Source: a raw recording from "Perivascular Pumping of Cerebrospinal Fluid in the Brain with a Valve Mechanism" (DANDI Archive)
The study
The authors image penetrating branches of the middle cerebral artery in living mice by two-photon microscopy, at 0 and 100 µm depth, and puff air on the whiskers to study functional hyperemia, the blood-flow response to neural activity. They ask how arterial wall motion could pump cerebrospinal fluid along the spaces around these vessels.

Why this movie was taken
It is one of many such recordings, not chosen for what it shows, and may be uneventful. Male C57BL/6JRj mouse 311, 80 days old, recording 9, 0 µm (upper) plane. FITC dye in the blood makes vessel lumens bright, so their width reports diameter; walls, surrounding fluid and neural activity are not labelled. Single grayscale panel: the round profile near the centre is the penetrating artery in cross-section, with other vessels around it. 178 frames, 0 to 89.04 s, each averaging 57 raw frames (about 0.5 s), so heartbeat pulsation is not resolved. By protocol: baseline 0-30 s, air puffs 30-60 s, no stimulus 60-89 s. Enlarged 3x; fixed contrast; no correction for motion or bleaching stated; scale not recorded; the picture may be rotated or mirrored. Comb-like edges are a scan artefact.

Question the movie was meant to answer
Does the artery's lumen diameter or outline change over the recording and, if so, how does this relate to the air-puff period?

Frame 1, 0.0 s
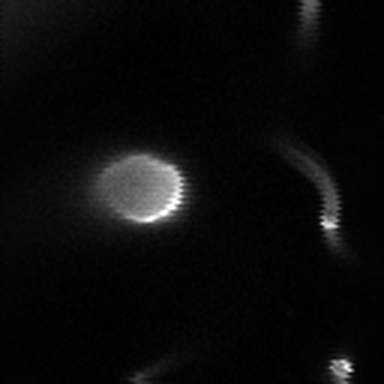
The penetrating artery carries blood from the surface branches of the middle cerebral artery down into the cortex, and its calibre is set by a ring of smooth muscle whose tone balances blood pressure. Outside that muscle lies a fluid-filled perivascular space, so any wall movement could displace cerebrospinal fluid. Only FITC-filled plasma is visible here; muscle, fluid space and neurons stay dark and must be inferred from the lumen's edge.

In other work, whisker stimulation makes barrel-cortex neurons and their neighbours release vasodilator signals such as nitric oxide, prostaglandins and potassium. The muscle then relaxes and the artery widens within a second or two, while spontaneous vasomotion makes calibre wander over roughly ten seconds even at rest. The air puffs from 30 s test whether this artery dilates beyond that wandering.

At the start of baseline the artery is open and perfused, with a smooth, slightly oval lumen four to five times as wide as the thin, probably capillary, vessel curving beside it. The lumen's brighter margin on the side toward that vessel probably reflects a tilted course or cell-poor plasma near the wall, rather than a wall structure. One frame cannot show how much tone the muscle holds; this outline is the reference.

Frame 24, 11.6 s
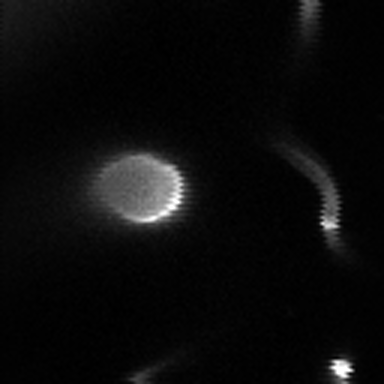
The artery holds its calibre through the first third of baseline, so its smooth muscle tone is probably steady, with contraction balancing blood pressure. The lumen keeps the same slightly oval outline and width, and the small differences at its blurred edge are no larger than the flicker between neighbouring frames. Vasomotion with a period near ten seconds would have had time for about one cycle, so any such swing here is too small to see. Slow wall movement is therefore displacing little perivascular fluid at this level; heartbeat pulsation may continue, but averaging hides it.

The small vessel profile in the corner beyond the curved capillary looks brighter and less mottled from about 6 s onward. Because FITC marks plasma and red cells exclude it, fewer red cells may be passing through that segment, although a slight focus shift could look the same. The unchanged artery argues against a change in arterial calibre as the cause.

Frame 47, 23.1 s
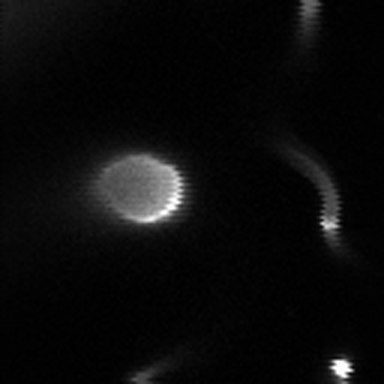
The artery still shows no visible dilation or constriction, so its smooth muscle is probably holding a steady tone against blood pressure as the baseline nears its end. The lumen keeps its width, oval outline and brighter margin toward the capillary through 23.1 s, with edge differences no larger than the frame-to-frame flicker. That is time for about two cycles of ten-second vasomotion, which strengthens the earlier reading that any such swing here is too small to see. Slow wall movement is therefore probably displacing little perivascular fluid at this level, and a sustained widening after 30 s would stand out clearly.

The small vessel in the corner stays bright, so whatever changed there early in baseline has persisted without the artery changing calibre. Fewer red cells or a slight focus shift both remain possible, and because each frame averages half a second, individual cells cannot be followed to decide.

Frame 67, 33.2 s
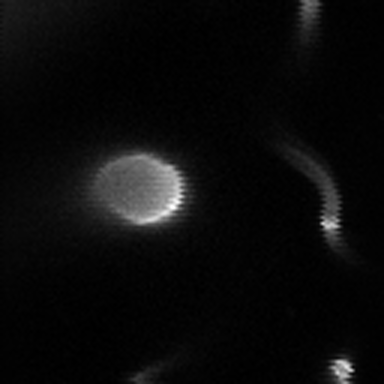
The artery is starting to dilate as the puffs begin, its smooth muscle probably relaxing and letting blood pressure push the wall outward. Through about 31.7 s the lumen keeps its late-baseline size. Its side away from the capillary moves out first, from about 32.2-32.7 s, and by 33.2 s the lumen is 3-4% wider on average, several times the flicker between neighbouring frames. The side facing the capillary has moved out less, so this is growth rather than tissue sliding sideways, although a slight focus shift could add to it, since the bright margin also dims. A delay of two to three seconds after the nominal puff onset fits functional hyperemia, and nothing like this step occurred in thirty seconds of baseline. If the wall is moving outward, it should be pressing on the perivascular fluid, which remains unseen.

The corner vessel turns dimmer and mottled by about 28.7 s, so red cells probably take up more of it. That precedes both the nominal puff onset and the widening, so neither explains it.

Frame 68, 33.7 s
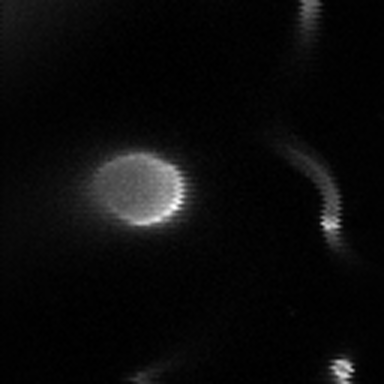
The artery is dilating fast, as its smooth muscle keeps giving up tone and blood pressure pushes the wall outward. In this half second the mean width of the lumen grows from about 4% to about 7% above late baseline, a step many times the flicker between neighbouring frames. All sides move out, the side away from the capillary about twice as far as the side facing it. Muscle relaxing around the whole circumference explains such growth; tissue sliding sideways would carry opposite sides the same way. The dimmer, blurred side could still be exaggerated by a small focus shift.

The timing, a few seconds into the nominal puff period, fits functional hyperemia and favours it over vasomotion, because the baseline held no swing of this size or speed. A wider lumen would narrow the perivascular space unless the surrounding tissue yields. The neighbouring capillary keeps its width but is shifting very slightly away from the artery, which suggests that the tissue does yield a little.

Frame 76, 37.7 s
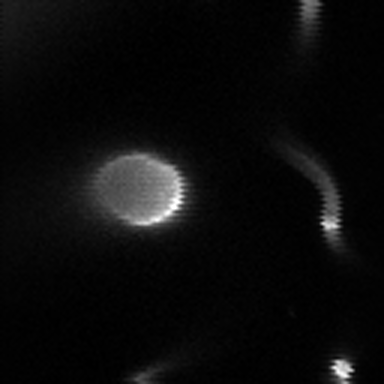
The artery passes its first peak and is already narrowing while the puffs nominally continue, so its muscle is probably regaining tone. The lumen widens to about 7-9% above late baseline at 34.2-35.2 s, then draws in on every side to about 5% by 37.7 s. In awake mice, arteriole dilation to air puffs on the whiskers likewise peaks within about the first five seconds (PMC9780254). The rise took about two seconds and the fall is gentler. A fall during stimulation could mean that the neural response adapts, that the puffs are not continuous, or that vasodilator signals fade; neural activity is unlabelled.

As the wall reverses, perivascular fluid pressed out by the widening should begin to return. The capillary shifts away from the artery by about 1% of the artery's width at the peak and then starts back, so the tissue between them probably gives and recoils with the wall.

The corner vessel brightens to about 37 s and the vessel at the field's border brightens abruptly near 35.7 s. Fewer red cells in each is possible; neither change follows the artery's smooth narrowing.

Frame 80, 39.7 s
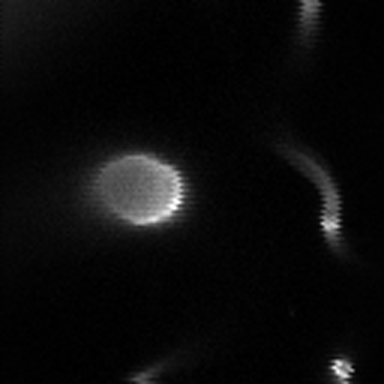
The artery goes on narrowing while the puffs nominally continue, its muscle probably still regaining tone. From 37.7 to 39.7 s the lumen falls from about 5% to about 3% above late baseline, so roughly two-thirds of the dilation is now lost. All sides draw in together, and the steady fall over several seconds is well above the flicker between neighbouring frames. The first widening was therefore a transient with a rapid rise and slower recovery, rather than the start of a plateau.

This fits a brief hyperemic response to the beginning of stimulation that adapts or is not renewed. A vasomotor swing released by the stimulus remains possible. The slow inward movement should be drawing fluid gradually back into the perivascular space, and the capillary drifts slightly back toward the artery as the wall retreats.

The corner vessel dims again by about 38.2 s while the vessel at the field's border stays bright. These vessels switch independently of each other and of arterial calibre, so local red-cell content is a better explanation than a shift of the whole focal plane.

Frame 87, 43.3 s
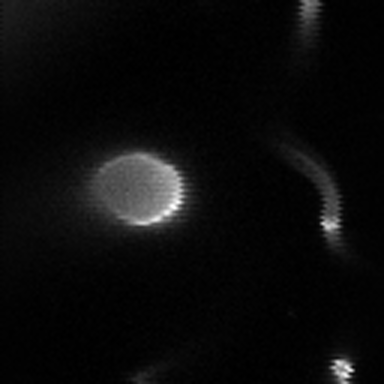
The artery dilates a second time while the puffs nominally continue, its muscle again giving up tone under blood pressure. The first transient runs down to about 2-3% above late baseline near 40.7 s. From about 41.7 s the lumen widens on all sides, reaching roughly 5-6% at 43.3 s, with the side away from the capillary moving farthest. The capillary shifts slightly away from the artery once more, so the tissue again probably gives as the wall presses outward.

This second rise comes about ten seconds after the first. It could reflect renewed neural drive, from another group of puffs or from the mouse's own whisking, or a vasomotor swing amplified by stimulation; in other work, whisking and body movement drive much of the spontaneous vascular signal (PMC8802326). One repeat cannot establish a rhythm, and the still baseline argues against vasomotion that was already present.

The vessel at the field's border dims by about a third within one frame near 41.2 s, just before the artery turns. Red cells probably filled it abruptly. The artery's brightness does not jump with it, which argues against a focus shift.

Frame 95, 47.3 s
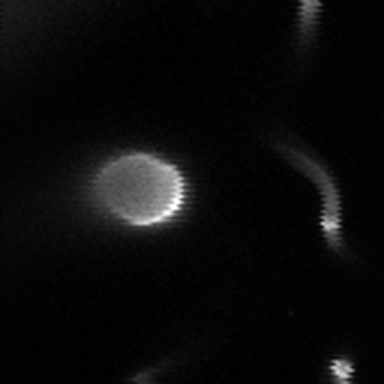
The artery reaches a second peak and then narrows again during the nominal puff period, so its muscle is probably regaining tone a second time. The lumen is about 5-8% wider than in late baseline at 43.8-44.3 s and falls to about 4-5% by 47.3 s, with its sides drawing in together. The artery therefore does not hold a plateau. As before, it widens over two or three seconds and gives the gain back more gradually.

Repeated transients of similar shape suggest that each burst of vasodilator signal fades and the muscle then recovers at its own slower pace, though vasomotion at this interval would look much the same. The outward push on perivascular fluid should be brief and its return more drawn out, as far as the lumen's edge reveals it.

The capillary drifts back toward the artery while keeping its width. The corner vessel stays mottled, and such texture survives averaging over half a second, which free-flowing red cells would probably blur away. Some cells may be lodged there, or the scan artefact may contribute.

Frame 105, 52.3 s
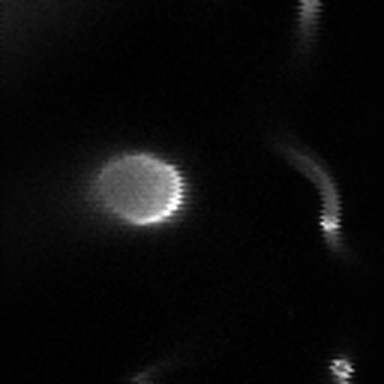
The artery keeps narrowing late in the nominal puff period, as its muscle slowly regains tone. From 47.3 to 52.3 s the lumen falls from about 4-5% to about 2% above late baseline, so roughly three-quarters of the second dilation is gone. All sides draw in, and the capillary drifts back toward the artery as the wall retreats. A slight focus shift could add to the inward creep of the dim side but would not explain the whole outline shrinking smoothly for eight seconds.

This decline is somewhat slower than the first, which had been followed by another widening after about ten seconds. No such rise has come at a similar delay here, which weakens a regular ten-second vasomotor rhythm. Fading vasodilator signals or an adapting neural response fit better, although neither can be seen. So gradual a retreat should let perivascular fluid return slowly.

The corner vessel brightens briefly near 48.8 s and is then mottled again, probably because its red-cell content is uneven, with no matching change in arterial calibre.

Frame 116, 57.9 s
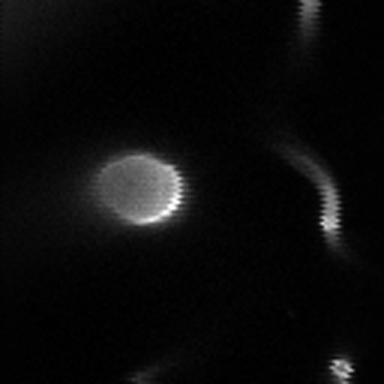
The artery returns almost to its baseline calibre during the nominal puff period and then begins to widen again. The lumen is only about 1-1.5% wider than in late baseline near 54.8 s, so its muscle has regained nearly all its tone. By 57.9 s it is edging outward to about 2-3%, mainly on the side away from the capillary. That last step is small, but it follows several frames of slow gain. Dilation is therefore not sustained through the puffs in this artery, and fluid displaced by the second widening should have largely returned.

The capillary changes at the same moment. Until about 56.8 s only a short spot near one end is bright, but by 57.9 s brightness spreads along the adjoining segment, with no clear change in width or course. Dyed plasma has probably replaced some red cells there, as their spacing or flow changed. The coincidence with the artery's turn may mean that flow is rising in both, but one event cannot show that, and the earlier two dilations brought no such brightening.

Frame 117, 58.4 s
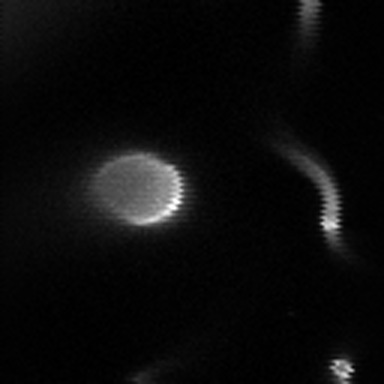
The artery is dilating a third time just before the nominal end of the puffs, its muscle giving up tone again. From 57.9 to 58.4 s the lumen goes from about 2-3% to about 3-4% wider than in late baseline, a step above the flicker between neighbouring frames. Every side moves out a little, most on the side away from the capillary, which continues the rise that began in the previous few frames. The wall should again be pressing on the perivascular fluid.

The capillary's brightness reaches farther up its curve toward the fainter segment and is now at its strongest, nearly 40% above its usual level, while its course and width hold. Plasma with fewer red cells probably now fills more of this segment, although half-second averaging hides the direction of flow. The artery's widening and the plasma-rich stretch may share a rise in flow. A focus shift is unlikely to explain both, because the corner vessel stays mottled and the artery's own signal dims slightly rather than brightening.

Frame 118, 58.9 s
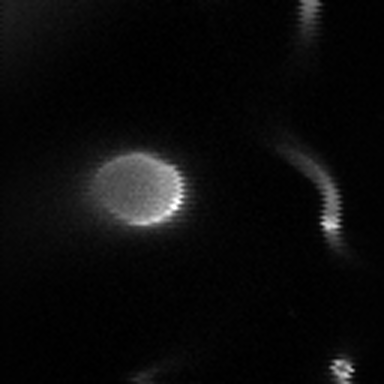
The artery continues its third dilation in the last second of the nominal puff period, its muscle still giving up tone. From 58.4 to 58.9 s the lumen grows from about 4% to roughly 5-7% wider than in late baseline, with every side moving outward and the side away from the capillary moving farthest. The step is several times the flicker between frames and as steep as the first widening. The wall should be pressing on the perivascular fluid now, though that fluid is unlabelled.

The capillary's brightening is already fading: its curved middle and farther segment dim, while the bright spot near one end, its course and its width remain. Red cells have probably re-entered a stretch that plasma filled for about a second. The capillary thus loses its extra plasma signal while the artery is still widening, so the two do not follow the same time course. The artery's bright margin also dims, as it did in the earlier widenings, so a small focus change may slightly exaggerate the growth.

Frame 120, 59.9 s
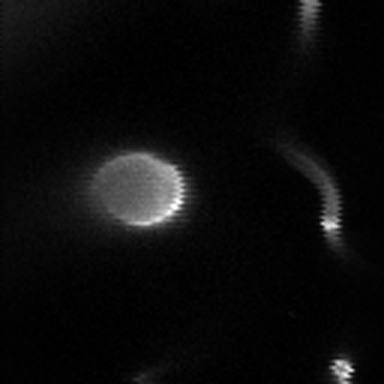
The artery reaches its third peak at the nominal end of the puffs, with its smooth muscle relaxed about as far as in the first dilation. From 58.9 to 59.9 s the lumen grows from roughly 5-7% to about 7-9% wider than in late baseline, most of the gain coming by 59.4 s, and its outline stays a smooth oval. The rise took about two seconds from its start. As the wall slows, it should displace less perivascular fluid. In other work, arteries often take several seconds to regain tone after stimulation, so a delayed narrowing would not be surprising.

The capillary shifts away from the artery by about 1% of the artery's width, as at the earlier peaks, so the tissue between them probably yields when the wall pushes out. Its curved segment dims a little further and is almost back to its usual brightness, which fits red cells refilling a stretch that plasma had briefly occupied. The bright spot near its end stays fixed, so it probably marks a bend through the focal plane rather than a passing plasma gap.

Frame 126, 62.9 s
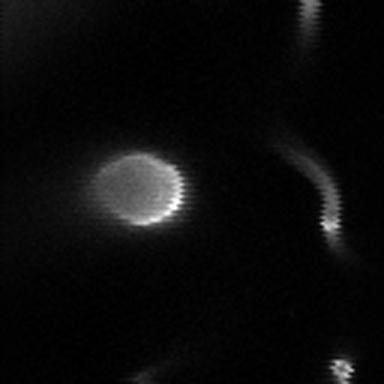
The artery is regaining tone just after the nominal end of the puffs, its smooth muscle contracting against blood pressure. The lumen stays near its third peak, about 7-9% above late baseline, until 60.4-60.9 s. It then draws in on all sides to about 4-5% by 62.9 s, so nearly half of the dilation is lost within two seconds. The fall is well above the flicker between neighbouring frames and resembles the recoveries from the first two peaks.

A lag of a second or so after the puffs fits vasodilator signals fading once stimulation stops. The earlier peaks also narrowed while the puffs nominally continued, however, so the end of stimulation need not be the trigger. The capillary moves slightly back toward the artery as the wall retreats, which fits tissue recoiling, and the bright margin of the lumen sharpens, leaving room for a small focus shift. If the wall is moving inward, it should be widening the perivascular space and drawing fluid back, which cannot be seen here.

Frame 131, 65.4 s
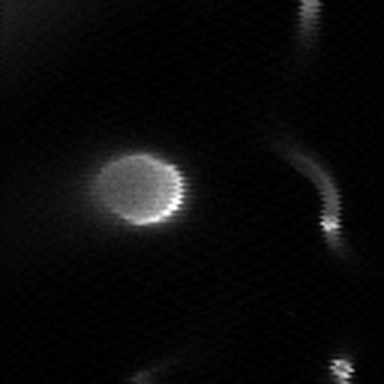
The artery narrows more slowly now, its muscle probably still regaining tone some five seconds after the nominal end of the puffs. The lumen pauses at about 4-5% above late baseline until 63.9 s and then eases to roughly 3-4% by 65.4 s, a small step that has not reversed. The rapid first part of the recovery has given way to a gentler one, which fits vasodilator signals fading gradually; a slow vasomotor swing remains possible. Slow wall motion should be drawing perivascular fluid back only gradually.

The capillary's curved segment is brightest at 63.4 s and dimmer from 63.9 s onward, with its course and width unchanged. Red cells probably take up more of its lumen again, leaving less dyed plasma. The artery's width changes little across this brief brightening, so arterial calibre is not its evident cause.

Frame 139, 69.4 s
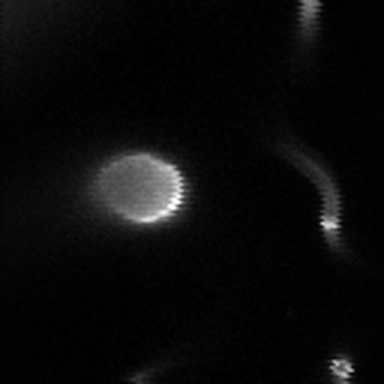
The artery goes on regaining tone about nine seconds after the nominal end of the puffs, its smooth muscle slowly contracting against blood pressure. From 65.4 to 69.4 s the lumen falls from about 3-4% to about 1-2% above late baseline, as the side away from the capillary draws in and the other borders follow by smaller amounts. The loss is only about 2%, but it accumulates steadily and continues the narrowing that began about 61 s, so the easing at 65.4 s was a slow stretch of the return rather than its end.

This gradual narrowing contrasts with the widenings, each of which developed within two or three seconds. It fits vasodilator signals fading and muscle contracting at a slower pace, although a small focus shift could contribute. The capillary also continues its slight drift back toward the artery, as expected if the tissue recoils while the wall retreats. If the wall is moving inward, the unseen perivascular space would refill with fluid gradually.

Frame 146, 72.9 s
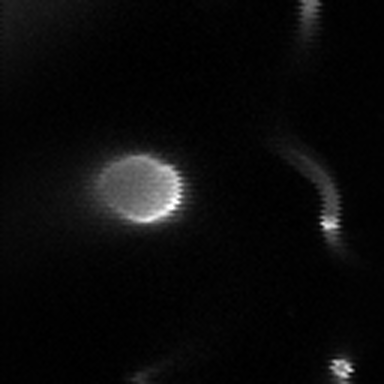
The artery completes its return to baseline calibre about eleven to thirteen seconds after the nominal end of the puffs, so its muscle has regained the tone lost in the third dilation. From 69.4 to 72.9 s the lumen loses the last 1-2% of its extra width and matches its late-baseline size from about 71 s. Most borders draw in slightly; each shift is small, but together they complete a steady decline.

The whole recovery took about ten seconds, against about two for the rise. That difference fits muscle that relaxes quickly to vasodilator signals and contracts again slowly as they fade, though a slower vasomotor swing or small focus drift remains possible. Such gradual inward movement should let perivascular fluid return only slowly. The capillary keeps its width and is back near its baseline position, so the tissue that gave way to the dilation has probably recoiled with the wall.

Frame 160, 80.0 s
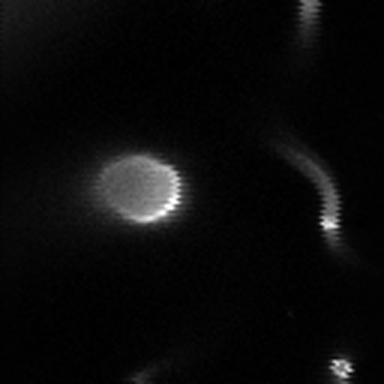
The artery is narrowing very slowly past its late-baseline calibre, so its smooth muscle is probably holding slightly more tone than before the puffs. From 72.9 to 79.0 s the lumen shrinks by only about 1%, and by 80.0 s it is about 2% narrower than in late baseline. The side facing the capillary retreats most. Each frame's change is close to flicker, but the drift runs one way for several seconds and the outline stays a smooth oval.

A small undershoot after hyperemia could explain it, as could a slow change in resting tone unrelated to the puffs, since calibre had also declined by about 1-2% across the baseline. A slow drift of focus or tissue cannot be excluded. Wall motion this slow should move little perivascular fluid.

The capillary's curved segment brightens modestly at 79.5-80.0 s with its course and width unchanged, probably because plasma briefly replaces some red cells. The artery shows no dilation here, so such brightening does not require one.

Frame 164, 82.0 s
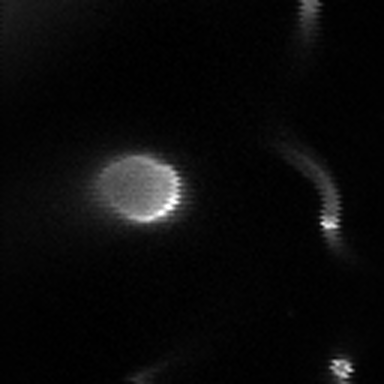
The artery holds a calibre about 2% below its late-baseline value twenty-two seconds after the nominal end of the puffs, so its smooth muscle is probably keeping a steady, slightly higher tone against blood pressure. From 80.0 to 82.0 s the lumen's mean width changes by less than the flicker between frames. The small inward step at 80.0 s has persisted, mainly on the side facing the capillary, which makes it more than a single-frame flicker. Whether it is a post-hyperemic undershoot or a slow drift of resting tone or focus is unsettled. Slow wall motion should be moving little perivascular fluid.

The capillary's curved segment dims again by 80.5 s and a little more by 82.0 s, with its course and width unchanged. Red cells have probably re-entered a stretch that plasma briefly filled. The artery's steadiness gives no sign of driving it.

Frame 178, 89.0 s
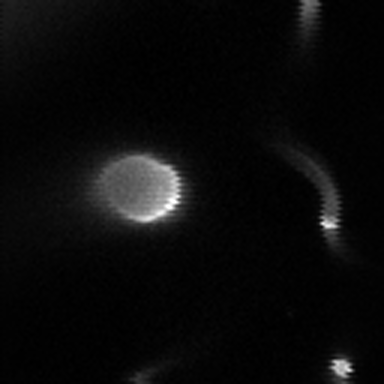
The artery ends the recording at a steady calibre about 2% below its late-baseline size, its smooth muscle probably holding a stable, slightly higher tone against blood pressure. From 82.0 to 89.0 s the lumen keeps its mean width and oval outline within blur and flicker, with no further dilation, so slow wall motion should be displacing little perivascular fluid. Across the movie, a quiet baseline gave way to three rapid dilations of roughly 5-9% within the nominal puff period, each followed by a slower narrowing. That fits functional hyperemia in repeated transients rather than one sustained dilation. One trial cannot prove it, and what set the timing of the second and third transients is unknown. Return to baseline calibre was complete by about 71-73 s; the slight further narrowing could be an undershoot or slow drift.

The corner vessel alternates between mottled and solidly bright from about 84 s, probably because its red-cell content is uneven, while the artery stays unchanged.

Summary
The penetrating artery sets its calibre by balancing smooth muscle tone against blood pressure. Its FITC-plasma-filled lumen stayed within about 2% through baseline. It then dilated three times: from about 32.5 s to a peak near 34.7 s, from 41.7 s to a peak near 44 s, and from about 57.5 s to a peak at 59.4-60.4 s. Mean width rose about 7-9%, 5-8% and 7-9%, probably because vasodilator signals relaxed the muscle.

Each rise took about two to three seconds. Each fall was slower, losing half its gain in about four to five seconds, as the muscle regained tone. The artery fell to about 2-3% above baseline near 40.7 s and 1-1.5% near 54.8 s, so it did not stay dilated through the puffs. It was back at late-baseline calibre by 71-73 s and about 2% below it from 80 s to the end.

The wall would push perivascular fluid out on dilation and let it return more slowly, but neither fluid nor muscle was visible. The capillary shifted slightly away from the artery with each dilation and came back. Red-cell-related brightness changes in small vessels mostly did not follow the artery.

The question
Yes. The lumen widens three times within the nominal puff period and narrows between, while the outline stays a smooth oval. The 23.1, 35.2, 40.2, 43.3, 55.8, 59.9 and 72.9 s frames show this best. The first dilation starts two to three seconds after nominal puff onset. The last peaks at nominal offset, so the narrowing after 61 s is the third transient recovering.

The quiet baseline and timing favour functional hyperemia. Two other recordings of this mouse, one at this depth and one 100 µm down, also show three dilations beginning near 33 s, which supports a link to the stimulus. In awake mice, 30 s of air puffs gave an early peak and then a growing late phase (PMC9780254); the deep trough here differs. The second and third dilations could reflect separate puff groups, the mouse's own whisking or movement, or vasomotion; none was recorded. A small focus change may exaggerate the peaks, because the lumen dims 5-10% as it widens. The late 2% narrowing may be undershoot or drift; those two recordings ended at baseline.

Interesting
1. All three dilations rose faster than they fell. Muscle may relax faster than it regains tone, which would push fluid out faster than it returns. I am confident of the timing, but not of the fluid effect. Dye in the cerebrospinal fluid with puff times and whisker video would test both the flow and what triggers each transient.

2. The capillary moved away from the artery by about 1% of the artery's width at each peak, while a more distant vessel near the field's edge did not. Brain tissue probably deforms as the wall pushes out; other work found that tissue displacement starts with arteriole dilation (PMC7441569). The wall also moved about twice as far on the side away from the capillary. Uneven stiffness, a tilted artery or blur could cause that. I am fairly confident of the capillary shift and less of the asymmetry. Labelled tissue and z-stacks would separate these.

3. The capillary brightened for about a second at 57.9-58.4 s, as the third dilation began, but also at 80 s without one and not at the first two. The corner vessel switched between bright and mottled, and its mottle often persisted through many half-second averages, so cells may lodge there. In other work, the same red cells staying in place across frames mark capillary stalls (PMC10495839). The brightness changes are clear, their cause is not; the scan artefact could also fix the mottle. Fast line scans counting red cells would test it.

